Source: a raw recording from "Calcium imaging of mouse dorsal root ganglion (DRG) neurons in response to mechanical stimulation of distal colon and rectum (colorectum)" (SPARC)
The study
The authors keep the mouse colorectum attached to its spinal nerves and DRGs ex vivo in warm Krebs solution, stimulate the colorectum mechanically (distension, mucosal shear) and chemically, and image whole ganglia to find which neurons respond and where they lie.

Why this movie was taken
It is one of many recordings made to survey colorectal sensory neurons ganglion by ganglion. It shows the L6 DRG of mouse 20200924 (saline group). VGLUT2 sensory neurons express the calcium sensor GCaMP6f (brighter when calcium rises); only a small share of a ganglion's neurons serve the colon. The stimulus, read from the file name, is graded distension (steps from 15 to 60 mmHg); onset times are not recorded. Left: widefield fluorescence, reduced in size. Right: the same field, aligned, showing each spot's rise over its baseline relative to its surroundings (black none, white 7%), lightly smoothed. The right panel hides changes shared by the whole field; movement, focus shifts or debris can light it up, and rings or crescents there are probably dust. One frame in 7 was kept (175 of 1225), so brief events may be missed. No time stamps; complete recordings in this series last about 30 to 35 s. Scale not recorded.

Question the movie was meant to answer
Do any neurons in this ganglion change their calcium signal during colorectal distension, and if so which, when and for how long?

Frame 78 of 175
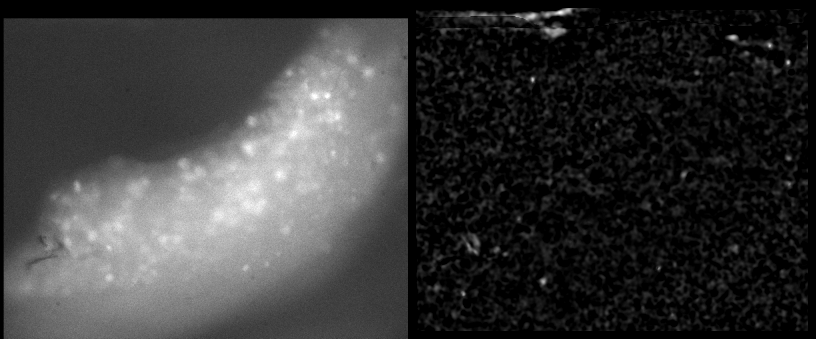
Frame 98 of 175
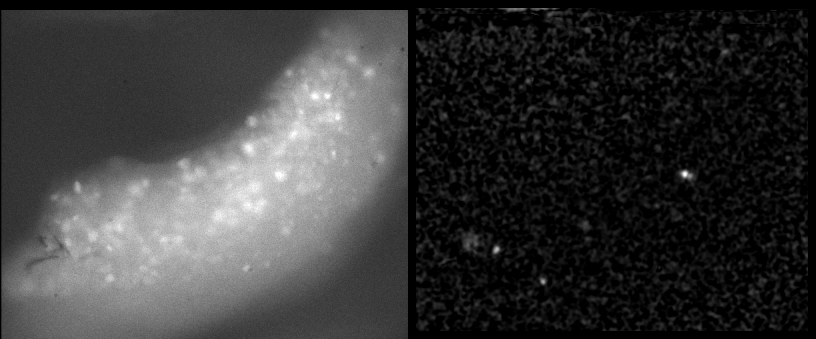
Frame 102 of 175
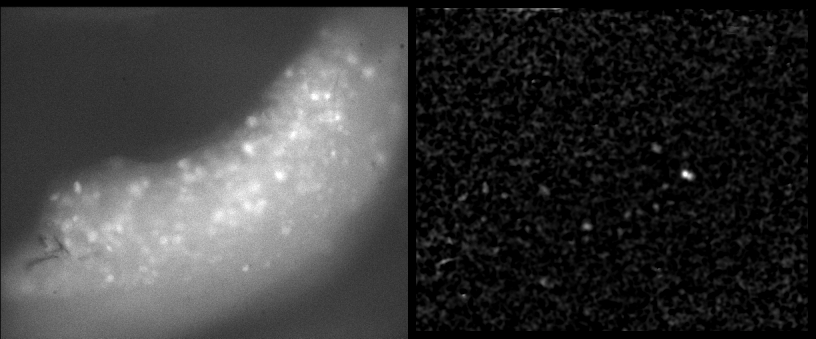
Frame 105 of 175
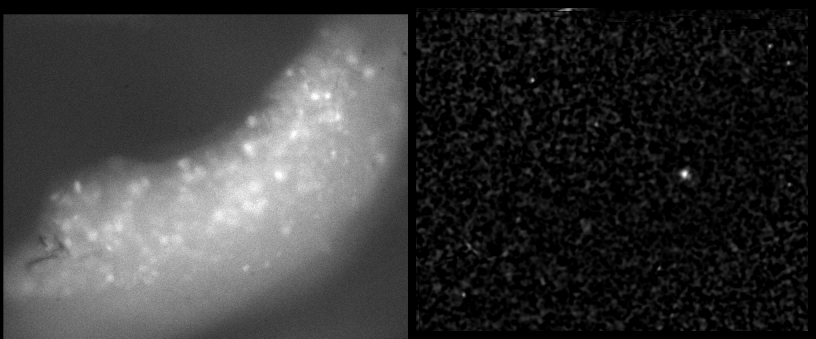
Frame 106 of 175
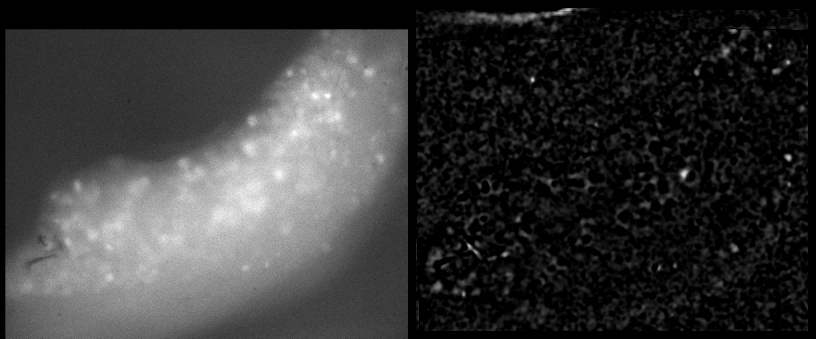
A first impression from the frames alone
One cell ramps up during the third displacement and stays raised to the end, through later movements. Seen: a faint patch at the third displacement grows over about 4 s into a compact strong spot. It keeps its place through the third return, the fourth displacement (when its neighbour becomes a dark hole) and the fourth return, and is still raised about 20 s later. The other two responders fade within seconds each time. Established: soma GCaMP6f normally falls within seconds once spikes stop. Inference: it could be a higher-threshold afferent with prolonged after-discharge, a cell with failing calcium clearance (mechanical damage), or release from internal stores. The clipped display hides any modulation during the plateau.

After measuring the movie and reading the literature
One sensory neuron stays lit after gut stretch
In a mouse ganglion, one nerve cell brightened slowly during the third gut stretch and stayed bright until filming stopped, but it did so in only one of three recordings, so whether the stretch caused it is unknown.

What could not be tested comes first. There is no spike recording, nerve block or full-rate trace, and the one available repeat test went against a dependable distension response: this cell switched on in 1 of 12 steps over three recordings of its ganglion.

The event itself is real. In raw fluorescence a compact spot beside a brighter soma stays near 10% above its surroundings through two steps, climbs over about 5 s once the third begins, and stays near 19% to the last frame. The climb happens while the tissue is held still, remains when frames at matched positions are compared, and is unmatched among 101 other somata. The centre clips in the 8-bit images, but unclipped flank pixels rise and stay flat too. Alignment, downsizing and frame-skipping cannot make a lasting one-cell rise, though they hide spikes. About 9 s, not 20 s, follow the last return.

The same ganglion at another focal plane adds most. In Lyr3 the spot and neighbour are two objects; the spot begins raised and fades over 7-9 s, with no step response beyond that of control somata. In Lyr1 it is flat, though blurred. If the layers were filmed in number order (inferred), the elevation outlived the movie and recovered, which argues against a dying cell. A plateau that loses nothing, followed by that decay, suggests calcium was being maintained, unless the sensor was saturated.

I favour continued low-rate firing as what held it up (about 55%). Calcium signals in this preparation sum above 0.5 Hz. Against this, the published soma decay of 1-2 s is faster than the decay in Lyr3, so firing must have tapered or clearance was slow. Whether distension triggered it is about even: onset came about 1 s after the step, but a random onset would fall inside some hold about half the time, and another cell fired with no step. Calling it a high-threshold colonic afferent is not supported.

Among five other movies, one, from another mouse, has a clear similar cell: it latches in step 2 and stays up, slightly declining. One more has a small unresolved riser, and the T13 movie has none.

The nearest paper opened, PMC6513768, says signals usually return within 1-2 s; the source paper's text mentions no such cell, and its trace figure was not viewable. Plateaus after long spike trains are known in DRG neurons. What remains new is modest: one cell followed for about 20 s and into another recording.

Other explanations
Trigger: a spontaneous bout coinciding with step 3, about 35%. For: 1 of 12 steps; cell 1 shows a rise with no step near frame 165. Against: onset timing; the other mouse's case.

Trigger or maintenance: reversible mechanical disturbance, slow clearance or store release, about 15% as trigger and about 30% as a contributor to the plateau. For: slow ramp; 7-9 s decay, slower than published. Against: larger step 4 adds no clear rise; recovery in Lyr3. Untested.

Sensor saturation producing the flatness: possible, untested. It would not create the rise.

Movement, focus or the bright neighbour, about 1%. For: neighbour becomes a dark hole in step 4. Against: change persists at matched offsets, two objects in Lyr3, and 101 somata do not match it.

Dust, under 1%: dust gives paired plus/minus spots about 8 px apart; this spot is fixed in tissue coordinates.

Display processing: excluded for the rise, since it is in the raw left panel and in unclipped pixels.

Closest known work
Nearest: PMC6513768 (passages opened): same lab, mouse L6 DRG, GCaMP6f, graded distension, same summation above 0.5 Hz. Differs: says fluorescence usually returns to baseline in 1-2 s; the passages read describe no cell staying raised across later steps. Left as new: one cell held for about 20 s and traced into another recording of the same ganglion, plus one similar case in another mouse.

PMC7991386 (opened): source-method paper; no such cell in the text read.

PMC6709205 (passages opened): parvalbumin DRG neurons, GCaMP6s; trains of more than 50 spikes can give a plateau in the decay. Differs: other cell class, electrical stimulus.

PMC11017743 (passages opened): spontaneous activity in DRG of inflamed mice; lidocaine reveals the true calcium baseline. Differs: pain models, not distension.

PMC13254814, PMC3791392, PMC5106201, PMC9330736 (word searches only): nothing matching found. Visceral-afferent afterdischarge is recalled, not located in an opened paper.

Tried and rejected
Residual shift and focus; neighbour bleed-through; display effect and clipping as the source of the rise; dust; simultaneous recording of Lyr2 and Lyr3, since the spot starts low in one and high in the other. An apparent small rise in Lyr3 steps 3-4 (+1.2, +1.3) was no larger than in control somata (0.9 +/- 1.8, 0.7 +/- 2.8), a weak test in step 4 because of defocus. The first pass on 480x532 movies used the wrong panel split, redone in a check. Several other start-to-end maxima in the main movie, e.g. x 291, y 74, were not followed up. Alignment, downsizing and keeping 1 frame in 7 cannot make a one-cell rise lasting about 97 kept frames, but they hide spikes and fast modulation.

